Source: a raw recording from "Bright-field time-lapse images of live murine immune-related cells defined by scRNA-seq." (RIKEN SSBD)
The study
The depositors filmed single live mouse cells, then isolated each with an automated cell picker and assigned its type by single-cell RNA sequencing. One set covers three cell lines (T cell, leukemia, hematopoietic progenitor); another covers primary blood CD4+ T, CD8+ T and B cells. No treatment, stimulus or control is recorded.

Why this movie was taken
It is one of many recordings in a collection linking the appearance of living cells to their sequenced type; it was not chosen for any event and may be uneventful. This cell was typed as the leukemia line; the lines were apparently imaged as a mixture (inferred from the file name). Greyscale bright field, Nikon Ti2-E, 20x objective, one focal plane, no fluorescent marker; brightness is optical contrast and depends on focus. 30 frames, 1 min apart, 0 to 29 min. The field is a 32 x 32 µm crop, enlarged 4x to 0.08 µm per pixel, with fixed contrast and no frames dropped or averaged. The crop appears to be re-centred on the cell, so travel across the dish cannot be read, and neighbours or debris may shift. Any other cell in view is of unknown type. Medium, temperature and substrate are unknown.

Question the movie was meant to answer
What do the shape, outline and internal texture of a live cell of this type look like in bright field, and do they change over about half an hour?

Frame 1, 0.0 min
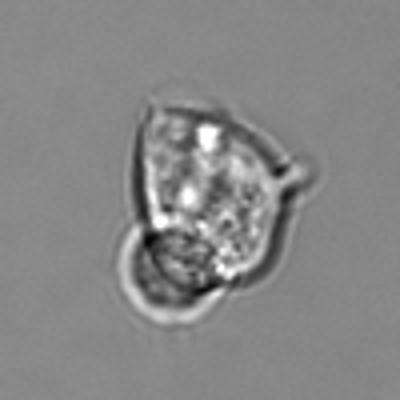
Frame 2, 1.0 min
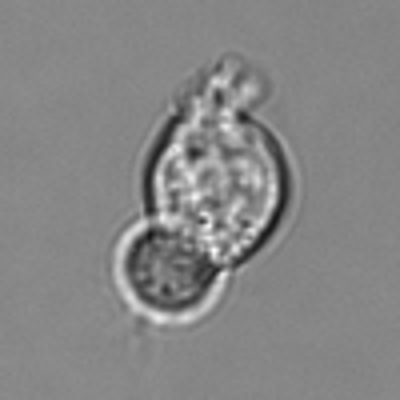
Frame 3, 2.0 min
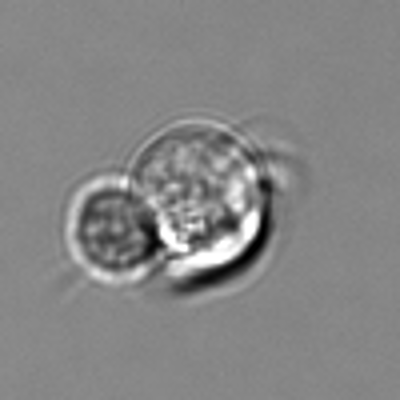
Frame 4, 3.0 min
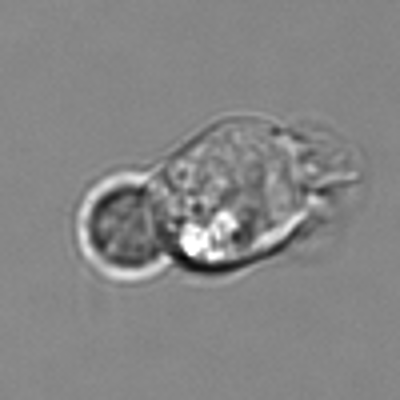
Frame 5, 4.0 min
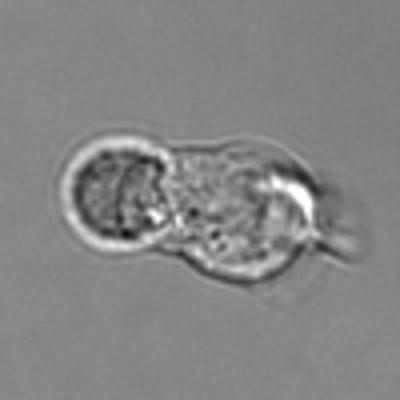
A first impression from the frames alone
The front body's rim contrast flips with the cell's mode of movement. Seen: the rear lobe keeps a bright outer rim nearly throughout. The front body has a dark outer rim in most frames from 0 to 8 min, a weak rim when stretched (9-10 min), a mostly bright rim like the lobe's from 11 to about 24 min, then a dark rim again from 25 min, strongest at 26-27 min and gone by 29 min. The first dark phase matches pivoting about a held lobe, the bright phase matches most of the sustained travel, and the second dark phase begins just before the reversal. Known: in single-plane bright field, rim sign depends on height relative to focus. Inference: the front may be lifted or loosely held in the dark phases and lie in the lobe's plane while travelling, so rim sign could be a label-free indicator of front attachment. The notes report rim differences at single times but not this switch. Lobe rim staying constant argues against a simple stage focus shift.

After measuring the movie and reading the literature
A crawling leukemia cell's front outline changes brightness
In 3 of 4 leukemia cells examined, the front of the cell at times has a dark outline while the rear keeps a bright one, probably because the front sits higher than the rear, but the height was not measured and the outline does not reliably tell how the cell is moving or attached.

The tests that would settle this, a z-stack for height and interference reflection for attachment, cannot be run on these movies. The test that could be run, rim against movement, came out mostly against the reader's idea.

The cell has a small round rear lobe and a larger granular front. The lobe is outlined in white. The front is outlined in black from 0 to 9 min, mostly white from 10 to 24, and black again at 26-28. The first switch holds at three thresholds (9 of 9 dark frames, then 13 of 14 bright at the middle one). The second is weaker: at the lowest threshold it averages zero, and the lobe also scores low in a few frames. A dark front with a bright rear occurs in 3 of 4 leukemia cells and 0 of 2 others, but the cells lacking it were rounder.

In bright field a cell acts as a weak lens. In simulation, an object below the focal plane of an inverted microscope shows a white rim, and one above it a black rim. Thin trailing threads, presumably on the floor, match the lobe. The front's outline also seems to cross over the lobe in some frames. A front sitting higher than the rear is therefore the best reading, but a front that rounds up without lifting would look similar. Against tilting, the black frames in this movie are not generally more compact.

The crop hides travel, but a faint fixed background pattern let me recover it; the weakest steps were rechecked and agree across the wider filters. From 0 to 10 min the lobe stayed put, moving under 1 um per minute, while the front swung through more than 100 degrees with a black rim. The cell then ran with a white rim. So far this fits the reader's story. But the cell turned at 25 min and ran back at nearly 9 um per minute, its fastest travel, with its blackest rim; at 14-17 min it was slow and white. Over the whole movie rim sign does not predict speed (front-only rho 0.24-0.31, circular-shift p 0.28-0.52). No single leukemia cell passed that test, 0 of 4; pooling the three that flip gives a marginal 0.048.

What is left is modest: rim sign probably reports height, not attachment or mode of movement. One unplanned detail, from one reversal, is that the return path lay within about 1 um of the outbound path for three frames.

The stated processing could not give opposite rims at two ends, though unexplained doubled outlines in another movie leave some doubt about the one-plane statement. The record reports none of this. The optics are known (PMC3928359); the example is new, the kind is not.

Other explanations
1) Front rounds or thickens so its middle rises, without lifting off: about 20%, and may combine with tilting. For: compact at 26-27 min. Against: spread (195-222 um2) yet dark at 0-8 min.
2) Stage or autofocus drift as sole cause: about 3%. Against: lobe and front have opposite signs in one frame. It could contribute at 27 min, when the whole visible rim is dark.
3) Change of refractive index or content: about 3%; reversal would need an index below the medium.
4) For 26-28 min only, passive detachment and drift: about 25%. For: compact, darkest, fastest; the progenitor cell, presumably loose, shows 10+ um/min steps. Against: retraces its track within about 1 um for three frames; front projection and rear lobe at 28 min; bright again at 29.
5) Scoring artefact: about 3% for the first switch, more for the second (fails on average at threshold 15). Rounded cells as positive control score mostly bright, lowest bright fraction 0.67 in plate8_80, 0.88 in the other two.
6) Projection, averaging or excerpting: the record states one focal plane, no frame averaging, fixed contrast, 4x bicubic enlargement. Enlargement and fixed contrast cannot make one end of a cell dark and the other bright. If several planes had been merged, overlapping outlines could mislead; doubled outlines in the progenitor movie are unexplained, so this is unlikely but not excluded. Cropping hides travel and cut off the front at 13 min. One-minute sampling misses faster flips.

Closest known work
Nearest opened: PMC3928359 (passages). Same: bright-field phase objects change sign through focus, and a bacterium standing above the coverslip is shown from z-stacks. Differs: calibrated in z, bacteria, no migration. Left as new: only the example of opposite rim signs on front and rear in 3 of 4 leukemia cells.
- PMC11520405 (passages): motile immune cells leave focus in time-lapse. Differs: phase contrast, treated as blur to restore.
- PMC7010256 (passages): CLL cells with front and uropod, polarised cells faster. No height or rim measure in the passages read.
- PMC7349263 (keyword check, no match for uropod, attached, lifted or out of focus): B-ALL motility by time-lapse.
- PMC8595366 (passages): neutrophil-like cells reverse in channels under light stimulation; direction flips before Cdc42 polarity. Differs: confined, stimulated, no height.
- PMC3212573 (abstract passage): amoeboid walking, gliding and swimming with different pseudopod adhesion; no rim readout.

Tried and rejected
- Dark rim as herald of reversal: 0 of 1 reversal. The turn is at 25 min (mixed rim); the darkest frames (26-27) fall during the return.
- Rim sign vs net speed in main: not significant, whole-cell or front-only.
- Rim sign vs turning angle: main -0.24 (p 0.25), plate8_80 0.30 (0.13), plate14_74 -0.05 (0.83); plate16_16 -0.41 (0.037, uncorrected for autocorrelation).
- Rim sign vs area as a general rearing test: fails in main; vs length only in plate16_16.
- Registration: narrow filters gave inconsistent weak steps; wider ones agree. Steps 18>19 and 23>24 were set by hand from the wider-filter peaks (18>19 as (-27,13), between the two filters' values). Path back-bearing 54 degrees vs about 61 for the thread in frame 25 (hand-placed line).
- All 10 searches are used; the last request was refused, so the literature check is incomplete.

